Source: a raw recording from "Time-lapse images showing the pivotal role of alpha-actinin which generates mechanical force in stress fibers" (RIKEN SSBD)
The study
The authors compare C2C12 cells expressing an shRNA against all four isoforms of the actin crosslinker alpha-actinin (a knockdown, not a knockout) with cells expressing a non-targeting shRNA. The recordings are confocal time-lapse of stress fibers, FRAP of GFP-actin, and phase-contrast migration movies on glass or 2.3 kPa polyacrylamide gel.

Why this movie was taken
It is one of several control recordings in the single-cell migration assay. Cells expressing the non-targeting shRNA were seeded sparsely on fibronectin-coated glass and grown overnight. Grey is phase contrast (Nikon BioStation IM, 37 C, 5% CO2); there is no fluorescence. There is one panel of 25 frames, 10 min apart, from 0 to 240 min, at 0.441 µm per pixel (field 353 x 265 µm). No stimulus or drug is recorded. Seven focal planes 2 µm apart were taken; only the sharpest overall is shown, so material at other heights may be blurred. Contrast is fixed, bright halos can clip, and drift is not corrected. A brightness change across the whole field is probably instrumental; stationary blurred rings or shading are probably out-of-focus material or optics. The recording was not selected for an event.

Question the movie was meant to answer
How do control cells behave on rigid glass over 4 hours, including their shape and any movement, for comparison with knockdown cells and with soft gel?

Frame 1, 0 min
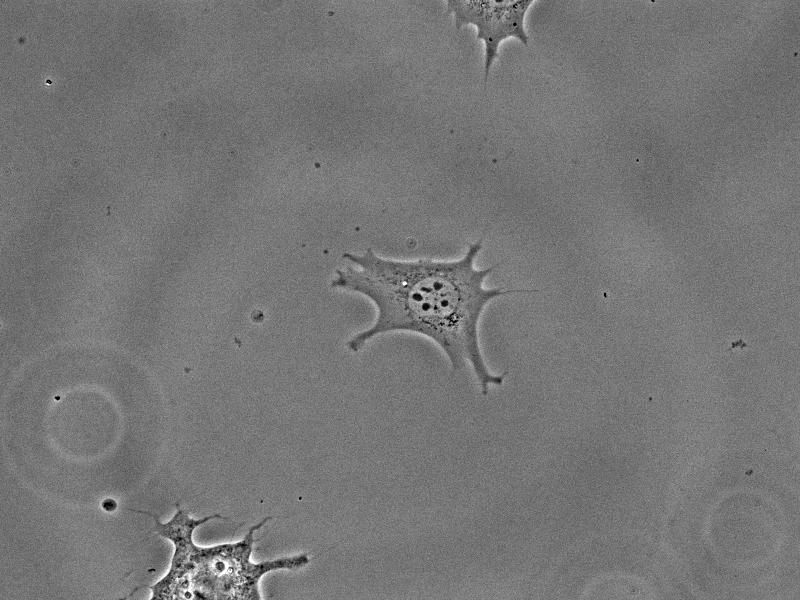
These are control C2C12 myoblasts, mononucleate muscle precursors with normal alpha-actinin, gripping fibronectin on glass too stiff for them to deform. From other work, integrins link the fibronectin to actin at focal adhesions, and alpha-actinin crosslinks the stress fibers that myosin II pulls on between those adhesions. Migration needs actin-driven protrusion at one side and adhesion release at another. The recording asks how this balance plays out over four hours, as a baseline for knockdown cells and for soft gel; phase contrast shows the outcome, not the fibers or adhesions themselves.

The central cell is well spread, roughly 70 µm across, and appears to be under tension: its edges bow inward between several pointed corners, the shape expected when a contractile cortex is held at a few strong adhesions. Its slightly oval nucleus, about 23 by 18 µm with several dark nucleoli, is in interphase, and granular organelles crowd around it. The cell has no single broad lamellipodium, so its direction is undecided or at least unreadable. The thin process beyond one corner could be a retraction fiber or an exploratory filopodium; only later frames can tell. Two neighbors, only partly in view, are also spiky. The lower one looks thicker, with granules and bright vacuole-like bodies. No cells touch, so contact should not steer them yet.

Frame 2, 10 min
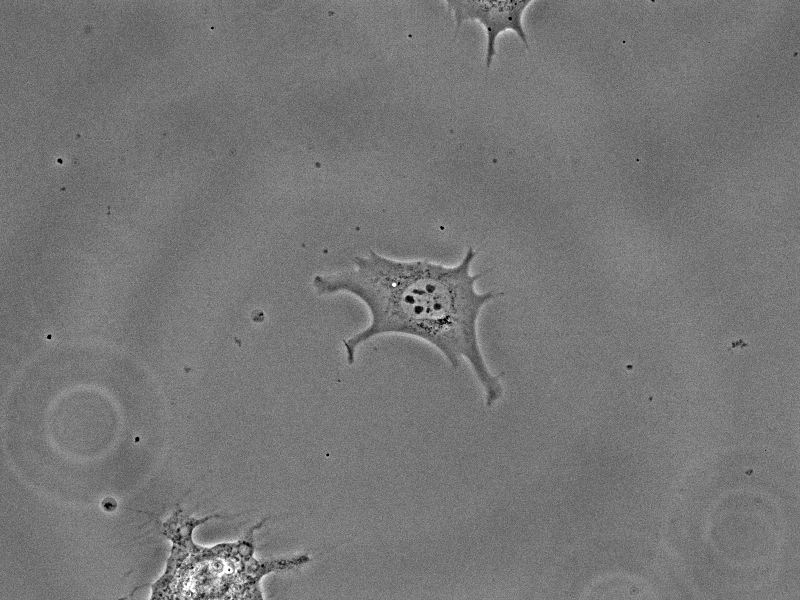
The central cell is beginning to polarize, pushing out on one side and letting go on the other. Its left arm has lengthened by about 9 µm into a blunt tip, and the lower-left corner has widened into a small dark-edged foot, probably a fresh actin-driven protrusion testing the fibronectin. On the opposite side, the thin process has shortened by roughly 15 µm and the upper-right corner has drawn in. That favors a withdrawing fiber over a growing filopodium, though one interval cannot exclude a failed probe. The nucleus has moved about 3 µm left while debris on the glass stayed put, so this is real movement. Polarity is still incomplete: the lower-right arm has extended too, and a small upper-left corner has retracted. The edges between anchors remain concave, as expected if tension persists.

The lower neighbor has suddenly lost contrast: the bright halo along its flank has fallen by about half and its arm has paled, while granules stand out around a nucleus-like outline. The central cell and the debris kept their contrast, so focus is not the cause. Its membrane has probably become leaky and is losing cytoplasm; in other cells, dry mass falls steeply when the membrane ruptures in lytic death (PMC6994697). The upper neighbor's long spike has shortened.

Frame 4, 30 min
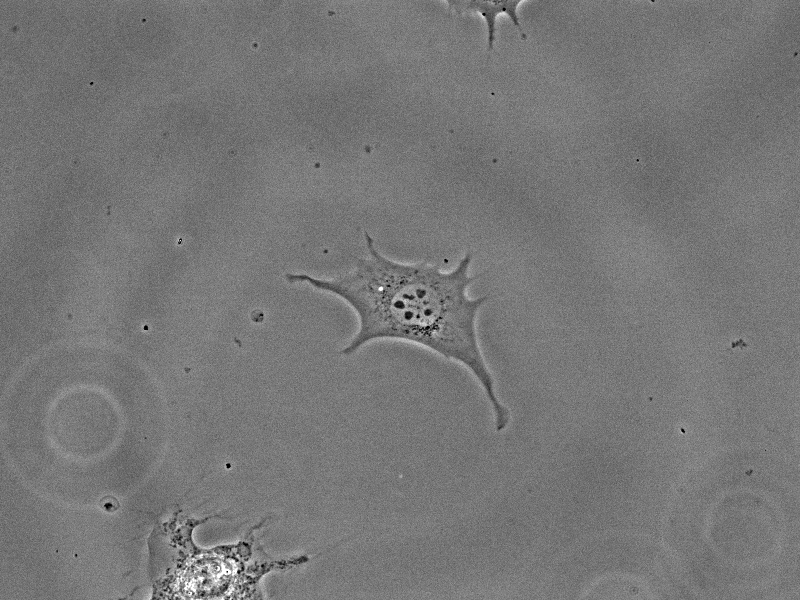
The central cell is being stretched along an axis between two opposing ends rather than committing to one front. Its left arm and its lower-right arm have each advanced about 11-12 µm, while the right-hand corner has drawn in about 7 µm. The nucleus has moved about 5 µm, mostly leftward and a little more slowly than before, so the left side may be winning, perhaps through stronger net traction or easier release on the right. The arms thinned as they lengthened, and the edges remain concave, as expected if actin pushes the tips while myosin II keeps the cortex taut.

Protrusions are still being tested. The lower-left foot first swung outward, then narrowed to a plain corner, so it did not become a lasting front. A spike about 8 µm long grew from the upper-left corner in the last 10 minutes.

The lower neighbor is probably dying by lysis. Its edge halo has fallen by about 60% since the start, its arms look beaded, and a smooth, pale bulge about 9 µm wide has appeared along its left flank. Because the cell is losing its contents rather than moving, this bulge is more likely a swollen or lifted membrane than a lamellipodium. The upper neighbor continues withdrawing out of view.

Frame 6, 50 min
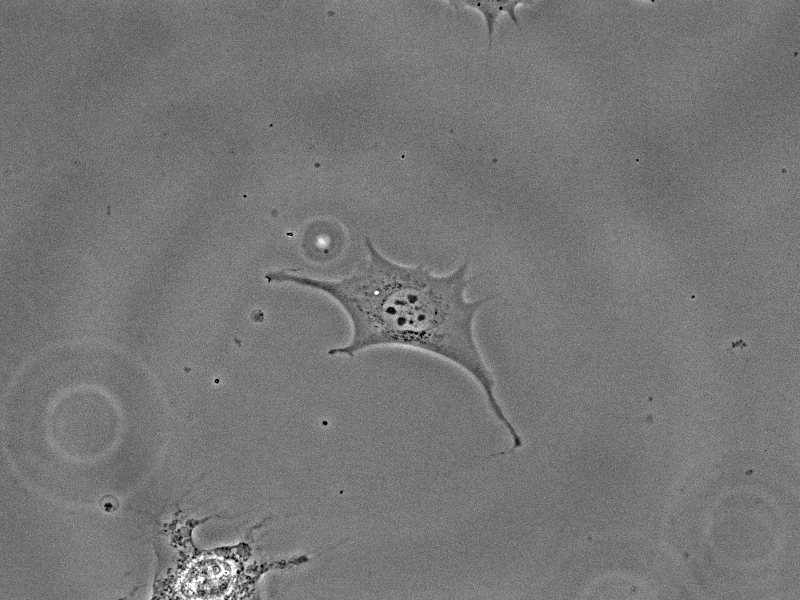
The central cell is still being pulled out along two opposing ends, but the left side now looks more like its front. The left arm has advanced about 9 µm at a steady pace. The lower-right arm gained about the same, mostly in the first 10 minutes; its fan-shaped tip then collapsed to a dark point, as if local actin-driven spreading stopped while the adhesion held. A thin thread beside that tip reaches beyond the foot's earlier outline, which fits a new filopodium better than a retraction fiber, though a brief unrecorded extension could have left one.

The lower-left corner is protruding again, by about 7 µm, mostly late, so its earlier narrowing was a pause. The nucleus moved about 4 µm left and down, bringing granules into a row beneath it, probably squeezed against the taut concave edge. Since the lower-right tip has not released, the body is shifting within a stretched cell.

The lower neighbor's pale bulge has drawn back about 4 µm, while its beaded arms and fine branches have stayed in place. That fits membrane settling on a dead or dying cell better than a failed protrusion. The upper neighbor has largely stopped withdrawing.

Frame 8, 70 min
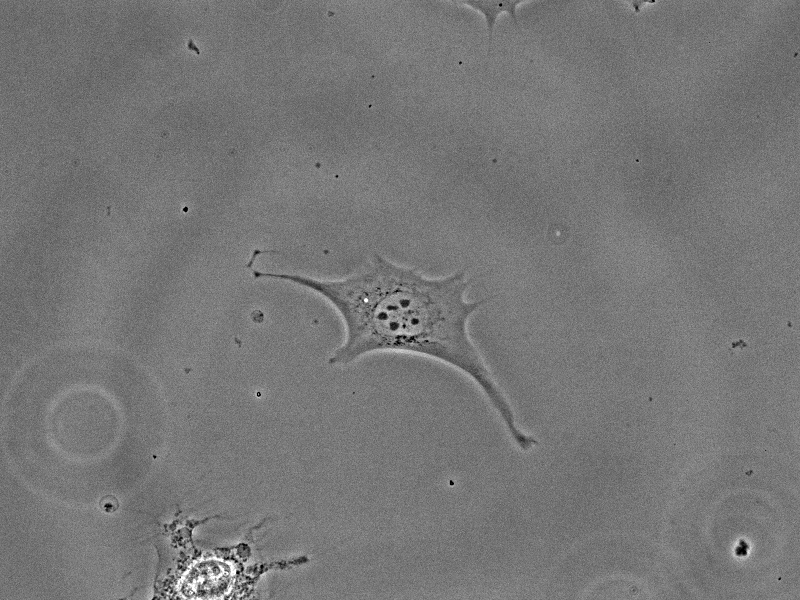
The central cell remains a tug-of-war between two stretched ends, and neither has become a settled front. Its left arm gained about 6-7 µm in the first 10 minutes, then the main tip stalled. A slender branched strand then appeared beside that tip, probably filopodial probing, although a brief thin sheet could have collapsed and left retraction fibers.

The lower-right tip slipped back about 3 µm as a thin veil spread along the arm, then moved out again as a small blunt foot, ending about 7 µm beyond its start. The anchorage here is therefore less fixed than I suggested at 50 min, and actin-driven spreading can restart. The thread beside it was gone within 10 minutes.

The upper-left spike withdrew about 8 µm, mostly early, while the lower-left corner briefly widened and then narrowed. The nucleus moved about 4 µm in a steady left-and-down direction, so the cell body keeps drifting the same way while the arms fluctuate. The lower neighbor's arms stayed motionless while its nucleus became sharply rimmed, as expected of a dead cell. Beyond the upper neighbor, a small dark foot has just come into view.

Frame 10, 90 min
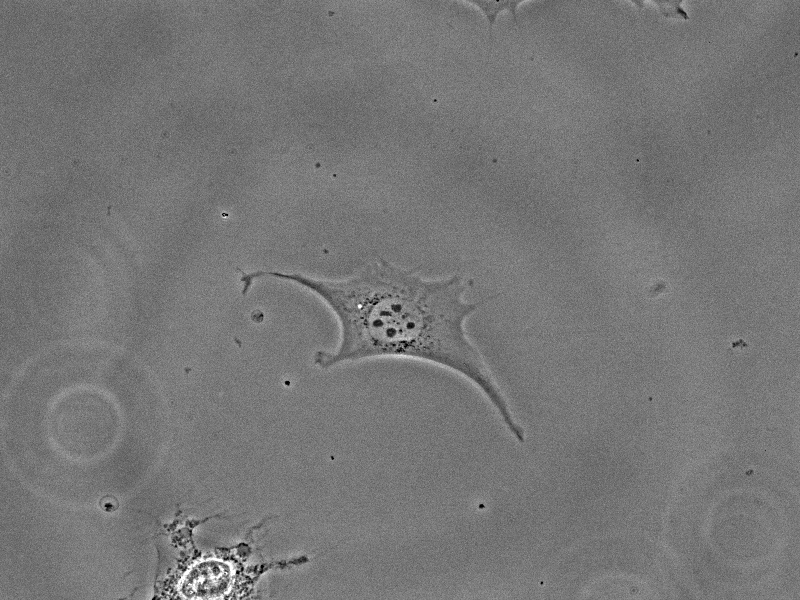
The central cell now leans more clearly toward its left side, as protrusion there outpaces the opposite end. The left tip slipped back about 3 µm while its branched strand folded into the arm, then advanced about 8 µm and formed a small forked foot; the strand was a short-lived probe or fiber, and the stall at 70 min did not last. The lower-left corner has gained about 6 µm and spread a small ruffled foot, mostly in the last 10 minutes, probably from renewed actin assembly.

The lower-right foot first collapsed to a thin, beaded tip, then retreated about 5 µm, suggesting partial adhesion release under contraction. The upper-right corner has drawn in slightly, leaving a dark speck that may be a membrane remnant. The nucleus has moved steadily about 3 µm left and down, consistent with this imbalance, though no broad front has formed.

The lower neighbor's remains barely changed. The dark foot beyond the upper cell has spread into a broader edge with a second tip. It could belong to a third cell or to the upper cell's own far side, since the margin between them lies out of view.

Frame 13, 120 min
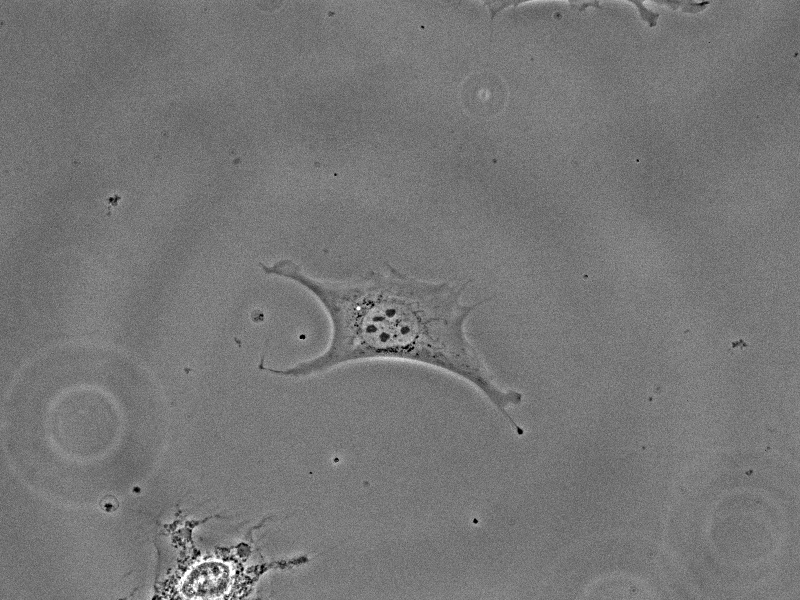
The central cell has moved its leading protrusion from one left corner to another, so its leftward lean survives without a fixed front. The upper-left arm's forked foot collapsed within 10 minutes. A dark fragment then lay where one branch had been, either shed from it or drifting debris, and was gone by 110 min. By then the tip had retreated about 10 µm, before a small fan spread beside it. Meanwhile the lower-left corner advanced steadily, about 25 µm in all, then thinned in the last 10 minutes to a narrow neck ending in a dark knot, either as its broad actin-driven edge collapsed or as it gave way to filopodial probing. The two corners may compete for actin or membrane tension, but timing alone cannot show that.

The lower-right tip put out a thin extension of about 10 µm, then lost it and slipped slightly behind its start, while a new foot emerged from the arm's side. The nucleus moved only about 3-4 µm left and down, so the body lags the probing arms.

The spreading edge beyond the upper cell now joins it in one continuous arc, so it is probably that cell's own far side. The lower neighbor is essentially unchanged.

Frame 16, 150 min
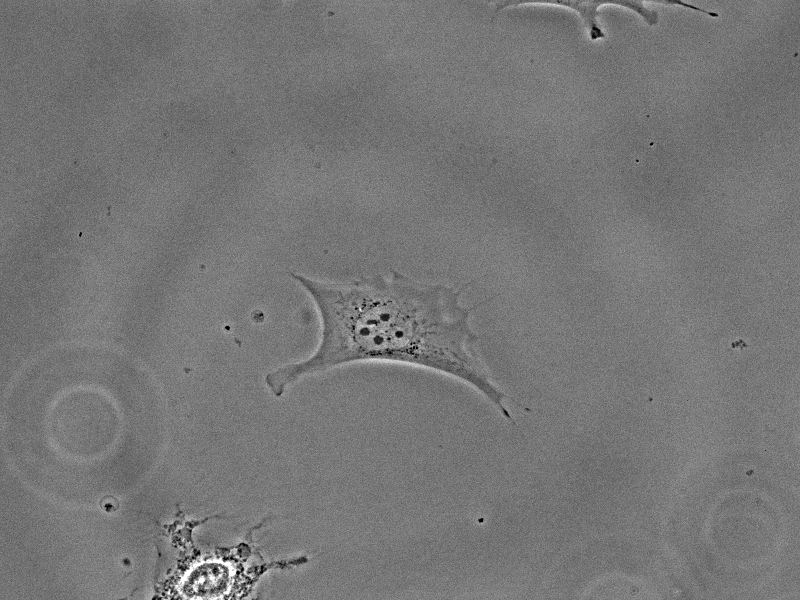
The central cell is losing weakly held ends while its body keeps creeping left. The lower-left neck pulled back about 16 µm within 10 minutes, which fits a collapsed, failing protrusion better than filopodial probing. That corner then rebuilt a broad foot, advancing about 12-13 µm at a lower angle, probably through renewed branched-actin assembly.

As this foot grew, the upper-left arm lost its fan and drew in about 13 µm, mostly in the last 10 minutes. The timing fits competition between corners but does not prove it. The lower-right tip retreated steadily by about 7-8 µm, and its side foot thinned to a strand, then mostly withdrew, leaving a speck, as if adhesions yielded to contraction. The nucleus and the concave left edge moved left about 3 and 4 µm. The right edge turned scalloped, probably from small, thin protrusions, and did not draw in, so the rear is not simply retracting.

The upper neighbor put out a dark foot, about 12 µm long, in the last 10 minutes; the lower neighbor barely changed.

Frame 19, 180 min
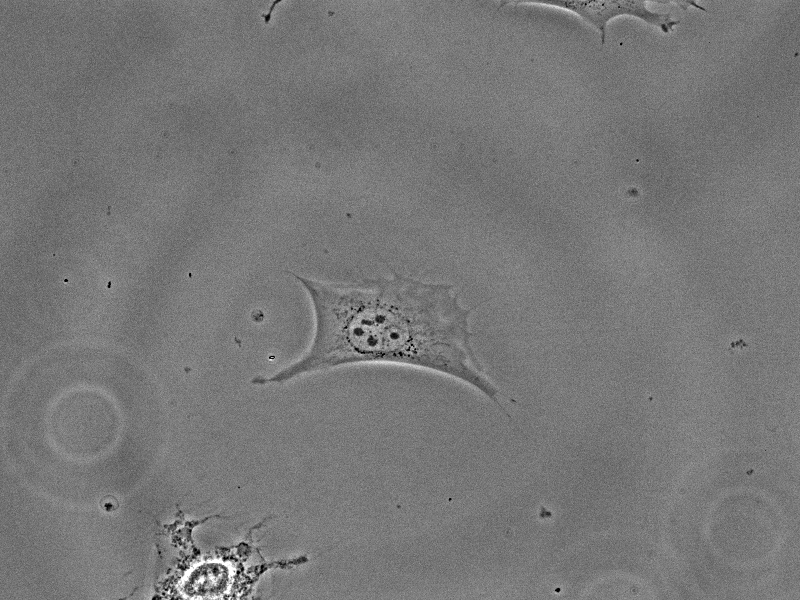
The central cell is still edging left, but only its trailing arm is giving way; the rear of the body holds. At the lower-right end, the blunt tip drew in about 10 µm, mostly in the first 10 minutes, leaving a thin strand to near its former position. The strand is probably a retraction fiber, still stuck to fibronectin after stronger adhesions released, perhaps under myosin-driven tension. The right edge beside the nucleus did not draw in, so the body is broadening leftward rather than moving as a whole.

The lower-left foot first lengthened, then swung left and spread, and collapsed by about 10 µm to a thin, necked tip in the last 10 minutes. It kept about 7 µm, so protrusion is again outrunning stable adhesion. The upper-left corner held still throughout, which weakens the idea of simple competition between corners. The nucleus and concave left edge moved left only about 2-3 µm, and the nucleus lengthened along the cell's long axis from about 25 to 27 µm.

The upper neighbor's dark foot shrank to a spike while another advanced about 9 µm. A dark-footed process, probably from an unseen cell, entered more than 100 µm from these feet. The lower neighbor barely changed.

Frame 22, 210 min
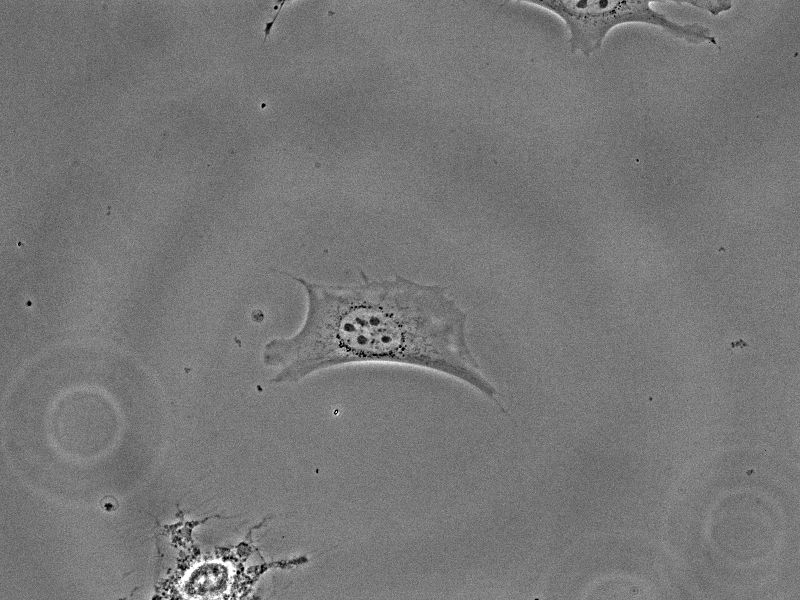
The central cell is replacing its lower-left front instead of maintaining it. The lower-left foot re-spread within 10 minutes and put out a thin veil along its lower side, which was gone 10 minutes later. Its tip then drew back about 7 µm. As it withdrew, a small dark nub on the concave left edge grew into a blunt lobe, advancing about 9 µm in the last 10 minutes. This is probably new branched-actin assembly overcoming cortical tension between anchors, so protrusion is not confined to corners.

The nucleus and concave edge moved left about 3-4 µm while the lower-right tip and its thin strand held, so rear release at that end did not drive this step; the right edge drew in only slightly.

The upper neighbor is migrating into view: its nucleus appeared as one foot advanced about 18 µm and another spread, then partly retracted. The nearby process gained about 8 µm overall and thinned. The lower neighbor barely changed.

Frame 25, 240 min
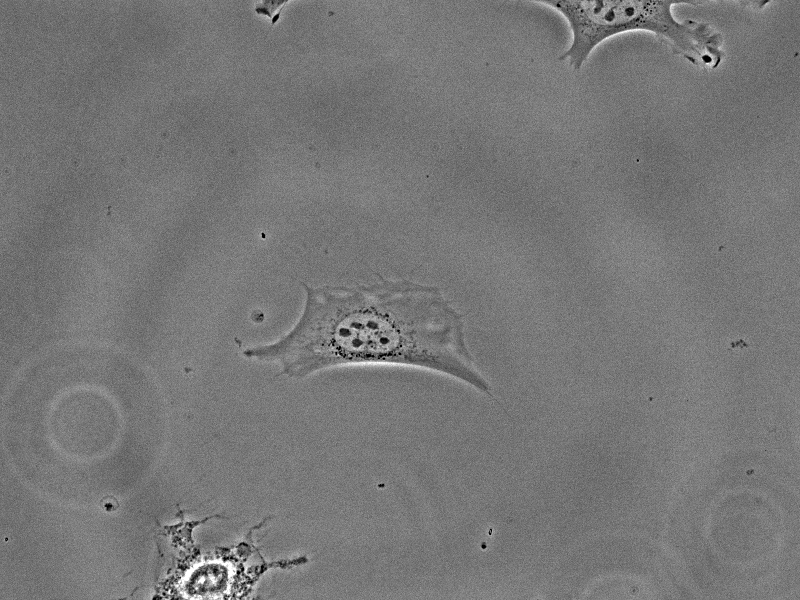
The central cell has turned the new lobe into its leading process, but it still has no broad, stable front. The lobe first narrowed to a pointed foot without gaining ground, then advanced about 8 µm with a club-shaped tip, and finally gained about 3 µm as it thinned to a dark point. Probably actin assembly restarted, then weakened while the tip adhesion held. The old lower-left foot retreated about 4 µm into a spiky shoulder, and the thin strand at the upper-left corner largely disappeared.

At the rear, the lower-right tip drew in about 2 µm while its thread stayed in place, supporting a retraction fiber. The nucleus shifted only 2-3 µm left and down. Over four hours this control cell has thus crept slowly on rigid glass, under apparent tension, through repeatedly replaced protrusions and partial releases.

The upper neighbor's nucleus came further into view; one foot advanced about 7 µm early, while another spread, then crumpled, possibly by ruffling. The nearby process withdrew about 8 µm. The lower neighbor barely changed.

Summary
C2C12 cells on stiff glass move when actin-driven protrusion, adhesion and myosin-driven contraction become unequal around the cell. The central cell began as a multi-cornered spread cell without a clear front. By 50 min two opposing ends had drawn out, and by 90 min they were roughly 140 µm apart. Its leading protrusion then changed place: the upper-left arm failed as the lower-left corner advanced (100-120 min), that corner collapsed and re-formed by 150 min, and a new lobe from the concave left edge took over at 210-240 min. The lower-right end drew in, mainly from 130 to 170 min, and left a probable retraction fiber. The nucleus moved about 33 µm left and down, faster before 90 min (about 13 µm/h) than after (about 5-6 µm/h). After 90 min the left edge advanced about 15 µm while the right edge beside the nucleus stayed within about 3 µm, so the body broadened more than it relocated. The upper neighbor first withdrew, then migrated into view by 210 min. The lower neighbor probably lysed in the first 30 min, and its remains then stayed in place. Adhesions and forces are inferred, not seen.

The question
The movie answers the question partly. It shows clearly that one control cell stays spread and angular, with concave edges, and creeps slowly (nucleus net about 8 µm/h) by replacing short-lived protrusions rather than keeping one broad lamellipodium. The 0, 50, 90, 180 and 240 min frames show the shape changes and displacement; the 10-min sequence shows the turnover. The upper neighbor confirms that control cells can move, but leaving and re-entering the field prevents full tracking. The lower neighbor should be excluded as dead or dying, not counted as slow migration. In two other control recordings, the nuclei of five cells moved roughly 14 to 110 µm net in four hours, and some of those cells spread broad ruffling sheets, so this cell lies in the slower part of a wide range and its lack of a broad front is not a general control trait. This movie alone cannot show effects of knockdown or soft gel.

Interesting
1. The lower neighbor probably died by lysis at the start. Its edge halo fell by about half within 10 min and 60% by 30 min while the central cell kept its contrast; a pale bulge rose and partly sank, the outline froze, and the nucleus became sharply rimmed and slowly shrank. Swelling, membrane rupture and a steep loss of dry mass mark lytic death in other cells (PMC6994697). High confidence in the loss of contents, low in its trigger; propidium iodide and annexin V would test it.

2. The central cell moved toward its smooth, concave left and lower edges, while its upper and right edges became ragged and the right edge largely held its place. Contractile arcs may hold the leading sides between anchors; in U2OS cells such arcs carry myosin II, although they can form without myosin IIA on patterned surfaces, so concavity alone does not measure tension (PMC8391736). The asymmetry is clear, the mechanism uncertain; live actin and paxillin imaging, traction microscopy and local myosin inhibition would test it.

3. The nucleus went from slightly oval (about 23 by 18 µm) to clearly elongated along the cell's long axis (about 28 by 17 µm), mostly after 150 min, as its outermost nucleoli moved from 12 to 18 µm apart and dark granules gathered around it. Elongated cells generally have elongated nuclei (PMC8730821), so stretching by the cell is more likely than growth before division, as the nuclear outline's area rose by only about 15%. High confidence in the change, low in its cause; 3D nuclear imaging with a cell-cycle reporter and LINC disruption would separate these.

